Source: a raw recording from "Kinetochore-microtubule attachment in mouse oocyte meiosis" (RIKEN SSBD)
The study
The authors ask how the stability of kinetochore-microtubule attachments is regulated in space and time during meiosis I in mouse oocytes, looking at Aurora B/C kinase and PP2A phosphatase.

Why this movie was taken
It is one of a collection of similar recordings of oocytes expressing different PP2A regulatory subunits (B56, B55 or PR72), each fused to three mEGFPs, apparently so that their distributions can be compared. This oocyte expresses the B56 fusion, identified by the folder and file names; the isoform is not given. No drug or other treatment is recorded. Left panel: fluorescence, a maximum projection of 17 confocal planes 1.5 µm apart; green is the B56 fusion, magenta is H2B-mCherry (chromosomes). Right panel: transmitted light, middle plane only. Frames are about 15 min apart, 66 frames from 0 to 976 min; one is missing and black. Scale 0.068 µm per pixel, field 30 µm. The meiotic stage at the first frame is not recorded. The projection hides depth. Whole-field jumps are probably microscope re-centring. Images are smoothed, gamma 0.8, with contrast fixed for this movie alone, so a weak channel can show mostly background; bleaching is uncorrected. The recording was not chosen for what it shows.

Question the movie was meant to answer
Where is the B56 fusion in the oocyte relative to the chromosomes, and does its distribution or brightness change over time?

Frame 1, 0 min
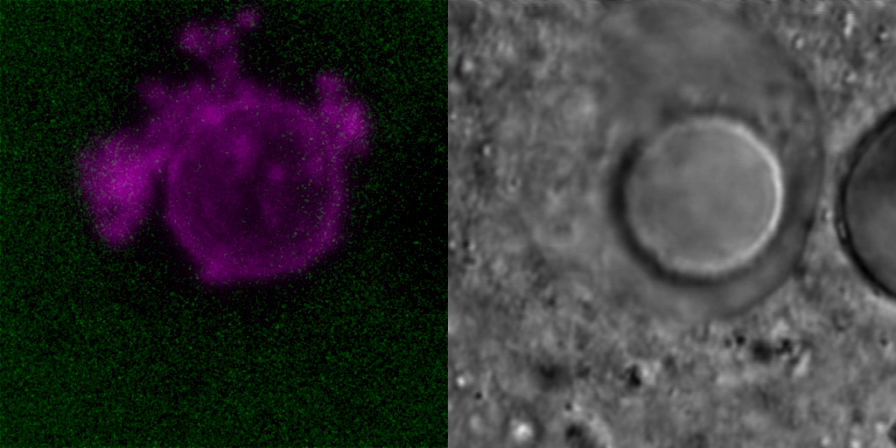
This is a mouse oocyte in prophase I, with its nucleus, the germinal vesicle, intact. In transmitted light, the smooth nucleoplasm, about 20 µm across, is set apart from granular cytoplasm and holds one large nucleolus of roughly 10 µm. H2B-mCherry shows the chromatin as a shell wrapped around that nucleolus, with clumps and strands reaching into the nucleoplasm; the chromosomes have not condensed into separate bivalents. This resembles the surrounded-nucleolus arrangement, which in other studies marks fully grown oocytes competent to resume meiosis. Whether this oocyte is still arrested or already committed to resumption cannot be told from one frame.

On resumption, the envelope breaks down, chromosomes condense, and a spindle assembles over hours without centrioles. Aurora B/C destabilises kinetochore-microtubule attachments, allowing errors to be corrected; PP2A-B56 counters this so that correct attachments last (PMC7072534). B56 subunits direct PP2A to its targets, in other cells through BubR1 at kinetochores and shugoshin at centromeres, and which site dominates depends on the isoform (PMC6398977). The recording asks whether B56 goes to such sites here, and when.

For now, the B56 fusion gives only a faint, grainy signal, about twice as high in the cytoplasm as across the nucleus, with no enrichment on chromatin. B56 is probably mostly cytoplasmic, but expression may be low or just starting, and the signal is close to noise. With no kinetochore-microtubule attachments yet, the attachment machinery has nothing to regulate.

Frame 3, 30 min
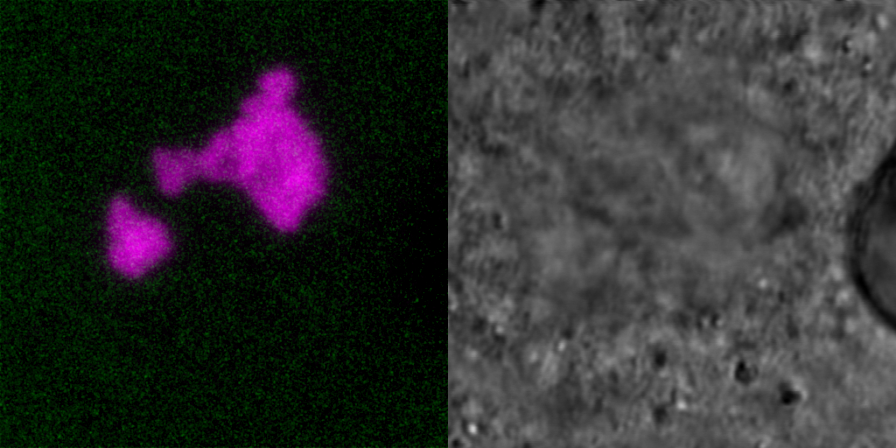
The oocyte has resumed meiosis. Within the first 15 min its germinal vesicle breaks down and its nucleolus disperses: both sharp outlines are gone, leaving only a less granular patch of former nucleoplasm. So rapid a breakdown suggests that the oocyte had already committed when recording began. In other studies, rising CDK1-cyclin B activity drives this step by phosphorylating lamins, nuclear pore proteins and nucleolar components.

The chromatin shell, about 12 µm across, collapses as its support disappears, first into a smaller mass with a dim centre, then by 30 min into a denser, filled clump. Another clump stays apart. H2B-mCherry brightens, as expected if condensin packs the same chromatin more tightly, though continued expression could add to it. Individual bivalents are not resolved.

B56 reverses its distribution as the envelope opens. At 15 min it is clearly higher across the former nuclear area than in the surrounding cytoplasm, the opposite of the intact nucleus, and by 30 min the difference has gone. Cytoplasmic B56 probably floods the organelle-free nucleoplasm and then evens out as cytoplasm mixes in. It shows no foci on the chromosomes, so this is access, not recruitment to chromatin.

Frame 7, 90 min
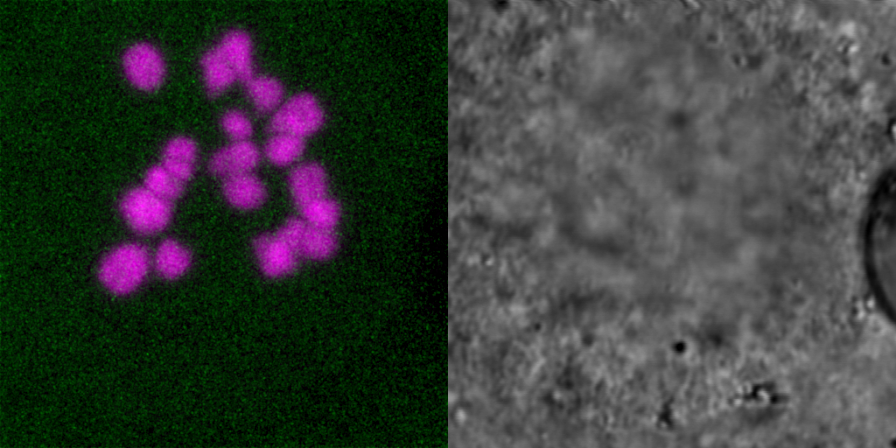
The oocyte is resolving its chromosomes from one another and spreading them apart, as in early prometaphase I. The clumped chromatin splits stepwise: the smaller clump divides in two by 45 min, the larger breaks into lobes by 60 min, and by 90 min there are many compact bodies, mostly 2-3 µm across. Some still touch or overlap in projection, so I cannot confirm the 20 bivalents expected in mouse. Condensin compaction and topoisomerase II untangling probably drive the separation.

The bodies also scatter, filling out a loose array about 16-18 µm across, within the less granular former nuclear region. In other studies, microtubules nucleated among the chromosomes form a ball and push them outward before a bipolar spindle forms. That could be happening here, but microtubules are unlabelled.

B56 stays diffuse, with no foci at possible centromeres. Its background looks higher at 75 and especially 90 min, but the transmitted light brightens in step, so this is probably stronger illumination, not accumulation of the fusion.

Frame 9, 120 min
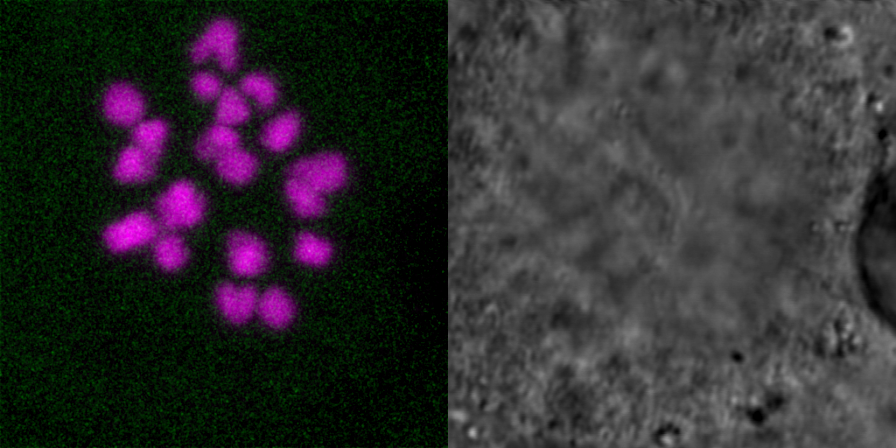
The oocyte is still in early prometaphase I, finishing the separation of its chromosomes and dispersing them further, with no alignment yet. The touching bodies along one side of the array come apart by 105 min, and by 120 min I can distinguish roughly 19-20 bodies, close to the 20 bivalents expected, although several overlap in projection.

Most of the rearrangement comes between 105 and 120 min: neighbours change position relative to one another, and the array lengthens from about 18 to 21 µm while staying about 16-17 µm wide. Differential movement means the chromosomes are being moved, not just carried along with the oocyte. Growing microtubules and chromosome-bound motors probably push them outward, but passive or actin-driven movement is possible. No belt, plate or clear spindle axis is visible.

B56 remains diffuse, without foci on or beside chromosomes. Its background falls again by 120 min together with the transmitted light, so it reports dimmer illumination and not loss of B56.

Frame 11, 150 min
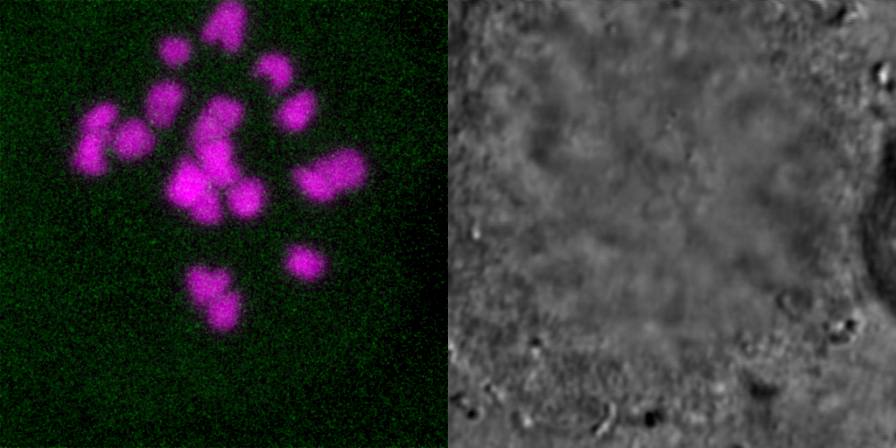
The oocyte is still in prometaphase I, and its chromosomes now move in different directions rather than simply spreading. Some go outward: the group on one flank shifts away from the centre, widening the array from about 16 to 20 µm while its length changes little. Others converge: by 135 min a bright bivalent from the edge has moved inward, and by 150 min six or seven bodies form a touching central cluster, leaving a wide gap to a few outlying ones.

Such opposed movements argue against passive drift and fit forces from microtubules and motors on individual chromosomes. In other studies, mouse bivalents ride the surface of a growing microtubule ball before forming a belt; the central cluster could be bivalents on its near or far face, overlapping in projection. No belt or plate is evident.

B56 looks modestly brighter through 150 min, but diffusely and together with the transmitted light, so illumination probably explains it. Faint specks over chromosomes barely exceed background grain, so centromeric recruitment is not established.

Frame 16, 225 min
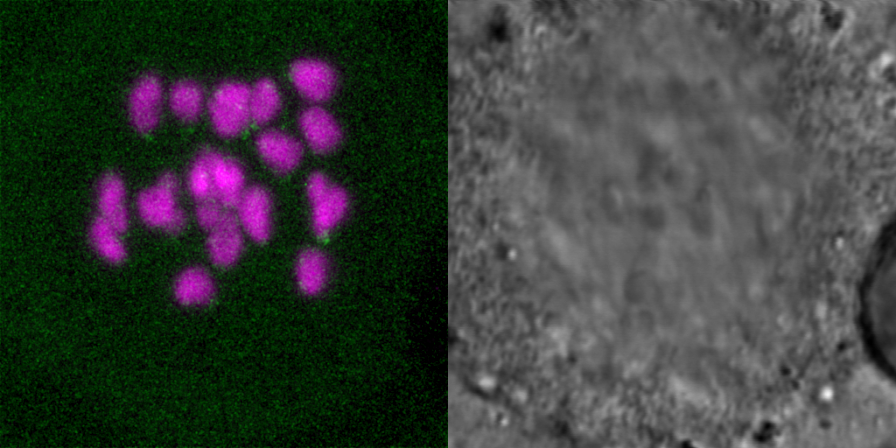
The oocyte is still in prometaphase I, but it is now gathering its bivalents. The array shortens steadily from about 22 to 17 µm by 210 min, then narrows from about 21 to 18 µm by 225 min. Neighbours keep changing places, and by 210-225 min several bivalents look elongated and roughly parallel. This fits microtubules beginning to orient or pull on them along a common axis, as expected when the microtubule mass turns bipolar. Neither spindle nor kinetochores are labelled, however, and the bivalents form loose rows rather than a plate.

B56 begins to gather at the chromosomes in this interval. A few spots stand out at their margins by 165 min, about a dozen by 195, and roughly 19 by 225, while the neighbouring cytoplasm has almost none. The brightest lie between neighbouring bivalents and at the tip of one at the edge. Their position suggests recruitment to centromeres or kinetochores, where PP2A-B56 could oppose Aurora B/C and help stabilise attachments. In mouse oocytes B56 has been placed both at inner centromeres and at outer kinetochores in prometaphase I (PMC12357305). Microtubule-organising centres beside chromosomes are an alternative. Most B56 remains diffuse.

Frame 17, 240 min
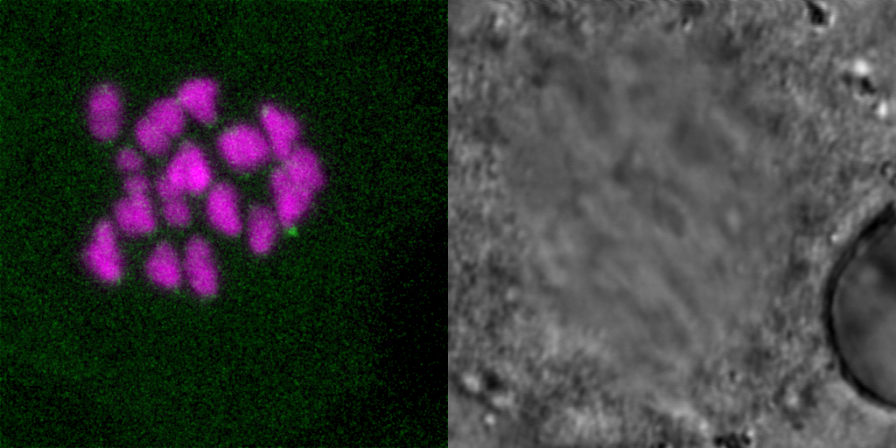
The oocyte continues to gather its bivalents in prometaphase I. The array contracts from about 18 × 17 to 16 × 15 µm, and the wide gaps between its rows close as neighbours rearrange. More bivalents now look elongated, and several lie with their long axes tilted the same way. Faint streaks in the former nuclear region run in a similar direction in transmitted light, so these may be bundled spindle microtubules stretching bivalents along an emerging axis. There is still no plate, and the microtubules are unlabelled.

B56 keeps one bright focus, now more compact, just beyond the tip of a bivalent at the edge, probably the one seen at 225 min. About a dozen weaker spots remain at the margins of other bivalents, again with almost none in the surrounding cytoplasm, so the signal is not confined to one object. That keeps the centromere or kinetochore reading open, although about 20 bivalents should offer some 40 kinetochore sites and the bright focus is far above the rest. It could be an unusually enriched kinetochore, a microtubule-organising centre or a protein aggregate. Otherwise B56 remains diffuse.

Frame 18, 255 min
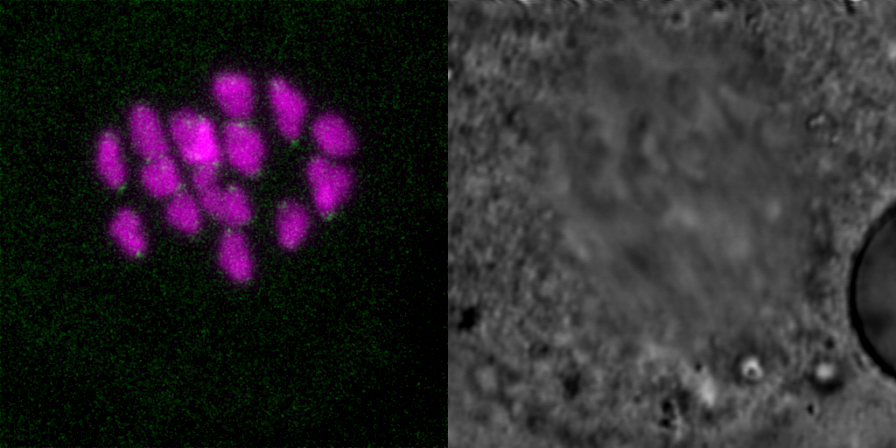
The oocyte is bringing its bivalents onto a common axis in prometaphase I. More are now separate, elongated and roughly parallel, while the array widens across their long axes, from about 16 to 17.5 µm, and stays about 14.5 µm along them. This is the geometry expected if a spindle turning bipolar pulls homologous centromeres toward opposite poles, but the bivalents still lie in several rows and the spindle is unlabelled.

B56 now stands out as many small foci, roughly 29 over and around the bivalents against one or two in a neighbouring area of cytoplasm. They sit at the tips of bivalents on opposite flanks and where neighbours meet end to end. The single bright focus of 240 min is no longer so dominant. Mouse chromosomes are telocentric (PMC7072534), so the ends of stretched bivalents are where centromeres and kinetochores should lie, and this many sites fits kinetochores better than a few organising centres. Diffuse B56 and transmitted light are both dimmer than at 240 min, so the fall in the diffuse signal is probably illumination; a darker background also makes weak foci easier to see, so some of the increase may be contrast.

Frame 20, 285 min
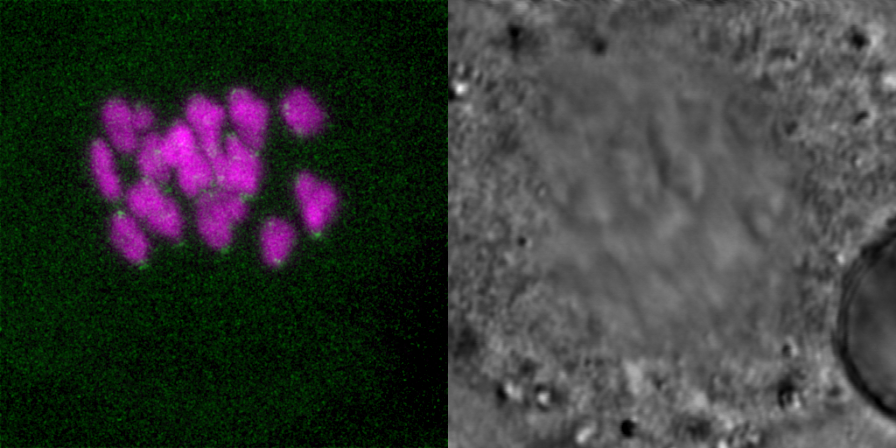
The oocyte is still congressing its bivalents in prometaphase I, with alignment incomplete. By 270 min most bivalents crowd into an oblique band, leaving a few outside it. By 285 min that band has loosened again, with bivalents on one flank spread over several rows. Overall the array still shortens along the bivalents' long axes, from about 14.5 to 12 µm, and narrows slightly, from about 17.5 to 17 µm. Such back-and-forth resembles the repeated attempts at biorientation described for mouse bivalents (PMC7072534), but neither microtubules nor attachments are visible.

B56 foci persist at bivalent tips through all three time points. One wedge-shaped pair of overlapping bodies keeps a focus at its pointed end throughout, and by 285 min an elongated bivalent at the edge has one at each end. Paired ends are where homologous kinetochores should sit, strengthening the centromere/kinetochore reading. The diffuse signal is higher again at 285 min, but so is the transmitted light. Both are back near their 240 min levels, yet about 31 foci now stand out against 13 then, so recruitment has grown and the change is not just illumination.

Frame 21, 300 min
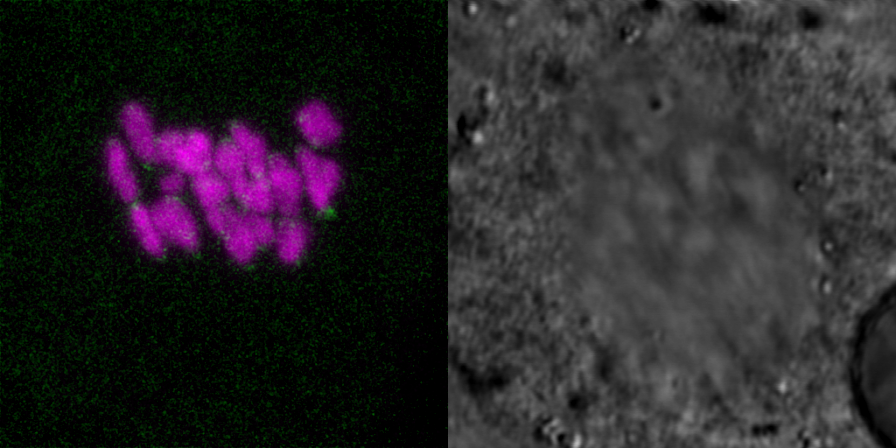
The oocyte is drawing its bivalents into a more compact band, still in prometaphase I. On one flank, bivalents lying on opposite sides of the band move inward from both directions, by roughly 2 µm, and the gap that separated the wedge-shaped pair from the main group largely closes. The array shortens slightly along the bivalents' long axes, from about 12 to 11 µm. Convergence from both sides suggests congression by kinetochore-bound microtubules or chromosome motors rather than drift, although one rounded bivalent remains outside and there are still several rows.

B56 stays at some 30 sites over the bivalents, many at their ends. The focus at the wedge's tip keeps its brightness, extending just beyond the chromatin, although the illumination drops sharply and diffuse B56 dims with it. A focus that holds its level in weaker light has gained B56 relative to its surroundings, so this looks like real local enrichment. The position fits a kinetochore facing a pole, perhaps under tension, but its unusual strength leaves a microtubule-organising centre possible.

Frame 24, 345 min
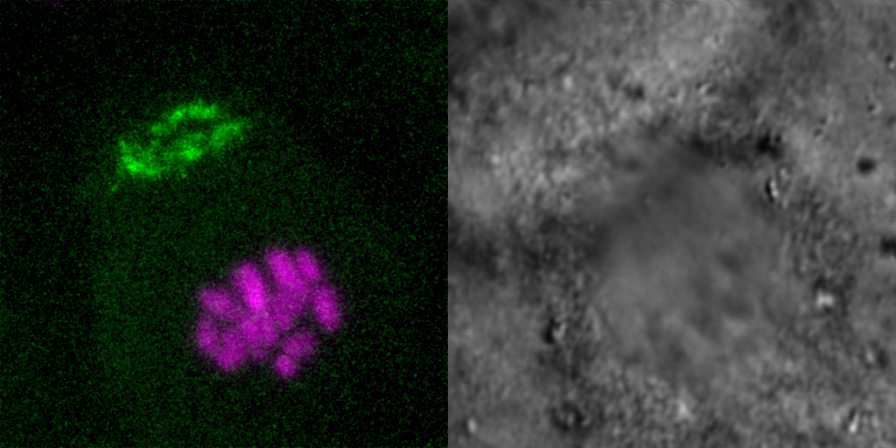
The oocyte has entered anaphase I. Through 330 min it was still compacting its bivalents, the array narrowing from about 16 to 13.5 µm with B56 at the tips and the wedge-shaped pair separated again. At 345 min the chromosome set in view has only about half the projected H2B signal and 60% of the area, and holds smaller bodies across about 10 µm, as expected once separase has released homologues. A trace of H2B at the edge of the field is probably the other set, most of it outside the view. Separation itself fell between frames.

B56 has moved to the space between the sets. It forms a bright, beaded ring about 9 µm wide, free of chromatin, 13 µm from the visible set and about as far from the H2B trace on the other side. That midway position fits the spindle midzone, not a pole; another B56-expressing oocyte shows beads between separating sets in the same way. The beads may be bundles of overlapping microtubules seen obliquely. In other cells Aurora B moves to the central spindle at anaphase (PMC7337490), and KIF4A can bring PP2A-B56 there (PMC12357305).

The tip foci vanish in the same frame, from about 23 to background level, although illumination is unchanged, so B56 has probably left the kinetochores as it loaded the midzone.

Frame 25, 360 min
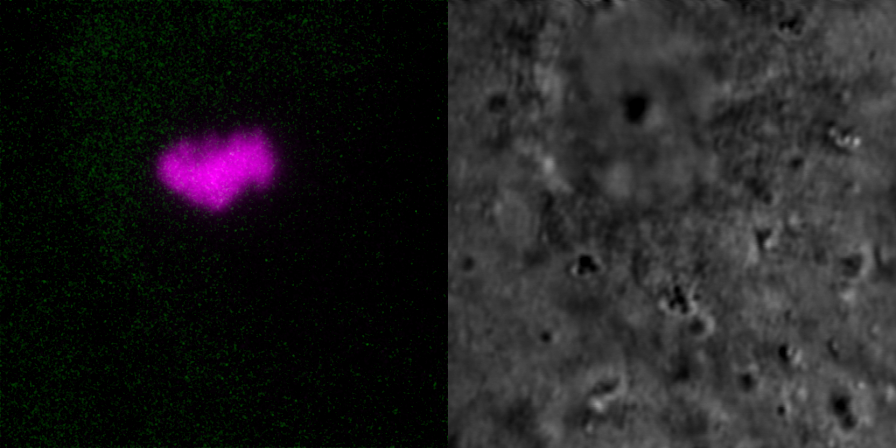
The oocyte is in telophase I, with the retained chromosomes drawn together. They now form a single fused, notched mass about 8 × 5.5 µm, and its projected area has fallen from 57 to 33 µm² in 15 min. No individual dyad can be followed from 345 min. Clumping of this kind is expected as CDK1 activity dips between the two divisions, without a nucleus re-forming. The surrounding cytoplasm is a more granular region with only a small smooth patch beside the chromatin, so the view has moved; some of the softness could be focus, but defocus would enlarge and dim the chromatin, whereas H2B here is more compact and brighter. The other chromosome set and the prospective polar body are out of view.

The B56 ring is out of view too, so its absence does not show that B56 left the midzone. No foci mark the chromatin margins. Illumination is low in this frame, which accounts for part of the weak diffuse signal, but foci were easily seen in similarly dim light at 300 min, so B56 has not returned to the chromosomes.

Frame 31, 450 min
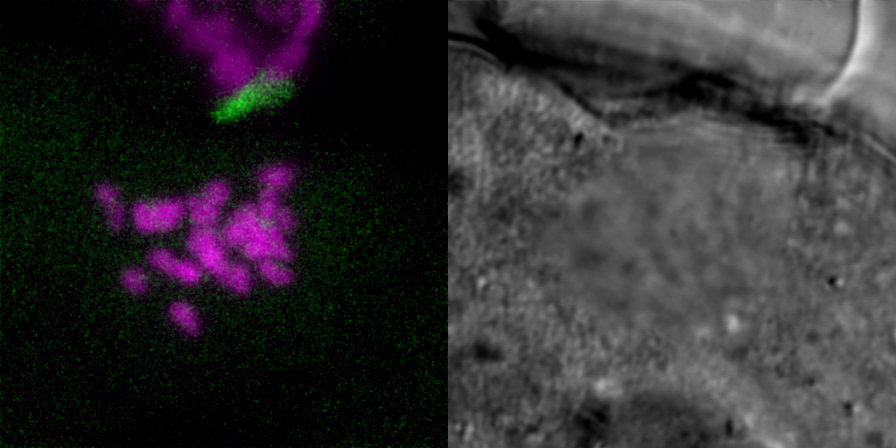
The oocyte has finished meiosis I and is entering meiosis II. Its fused chromosome mass stays compact, about 8-10 µm long, through 405 min, lengthens to about 12 µm by 420, then resolves into separate bodies spread over roughly 13 × 11 µm by 450. They are probably dyads freed as a new spindle assembles. Beyond the oocyte cortex lies a dimmer, hollow H2B-mCherry mass, in view from 435 min and most likely polar-body chromatin; its extrusion was not seen directly.

B56's brightest signal is now a compact plate, about 4 µm across, between this mass and the oocyte, where a midbody should be. It is narrower than the 9 µm ring of anaphase, as expected if the midzone is squeezed by cytokinesis. In other cells PP2A-B56 counters Aurora B at the central spindle. B56 also returns to the chromosomes: weak foci appear along the lengthening mass from 420 min, when dyads are being released and a new spindle would need kinetochore regulation again. Diffuse B56 falls off outside the oocyte, supporting a real cytoplasmic pool.

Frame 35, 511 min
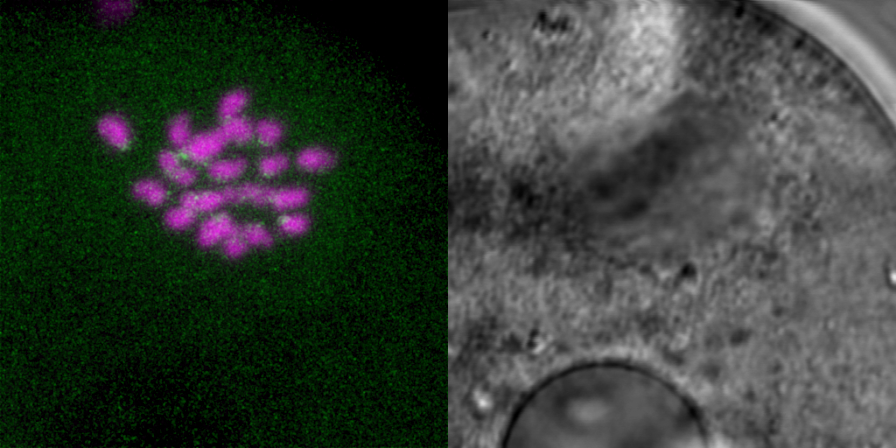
The oocyte is in what looks like prometaphase II, sorting its dyads on a new spindle. Chromosomes that overlapped at 450 min are individually visible by 480, and by 511 I count about 20. Mouse has 20 bivalents before division and 20 dyads after, so the number alone cannot prove division; the smaller bodies, mostly about 2 µm long, and the chromatin outside the cortex favour dyads. From 496 to 511 min, the array shortens from about 12 to 11 µm and several dyads line up in rows, probably under microtubule pull, but there is no plate. One dyad stays apart from at least 480 min.

B56 foci now multiply, from about a dozen at 450 min to roughly 18 by 511, close to one per dyad. They lie among neighbouring dyads, on the isolated dyad and at a flank dyad's end. One focus per dyad fits telocentric centromeres, where shugoshin recruits PP2A-B56 in other work. Diffuse B56 also looks higher by 511 min, partly because that frame is more brightly illuminated. The presumed midbody signal stays beside the polar-body chromatin, still just in view at the field's edge at 480, then leaves, so its loss is untested.

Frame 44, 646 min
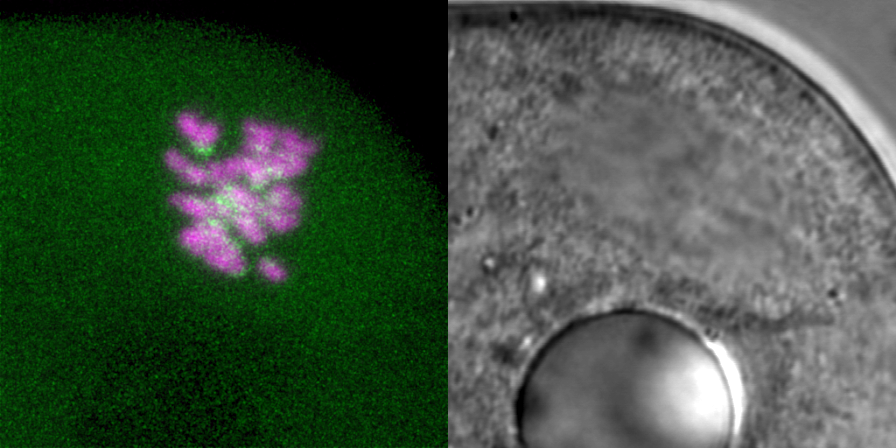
The oocyte is aligning its dyads into what looks like a metaphase II arrangement, and B56 now concentrates at the middle of that arrangement. The isolated dyad is no longer apart by 541 min, though another strays briefly around 586. The array shortens along the dyads' long axes from about 14 to 8 µm by 631, while staying about 11-12 µm across. Faint streaks in the organelle-poor zone run the same way, probably spindle microtubules. By 646 the rows loosen and tilt, with the array about 10 µm wide; the view has shifted, so this may be rotation. No chromatin sets move apart, so there is no evidence of anaphase.

B56 foci increase to nearly 30 and brighten, forming an interrupted midline at 631 between facing bodies. This fits sister centromeres held together at the plate, with arms pointing outward, better than free outer ends; shugoshin and PP2A-B56 are reported at centromeres in metaphase II oocytes too (PMC12357305). Diffuse B56 also rises. Stronger illumination accounts for part of this, and greater expression or changed depth could add to it, but the signal over the chromatin stays nearly twice that beside it, so the midline is not a by-product.

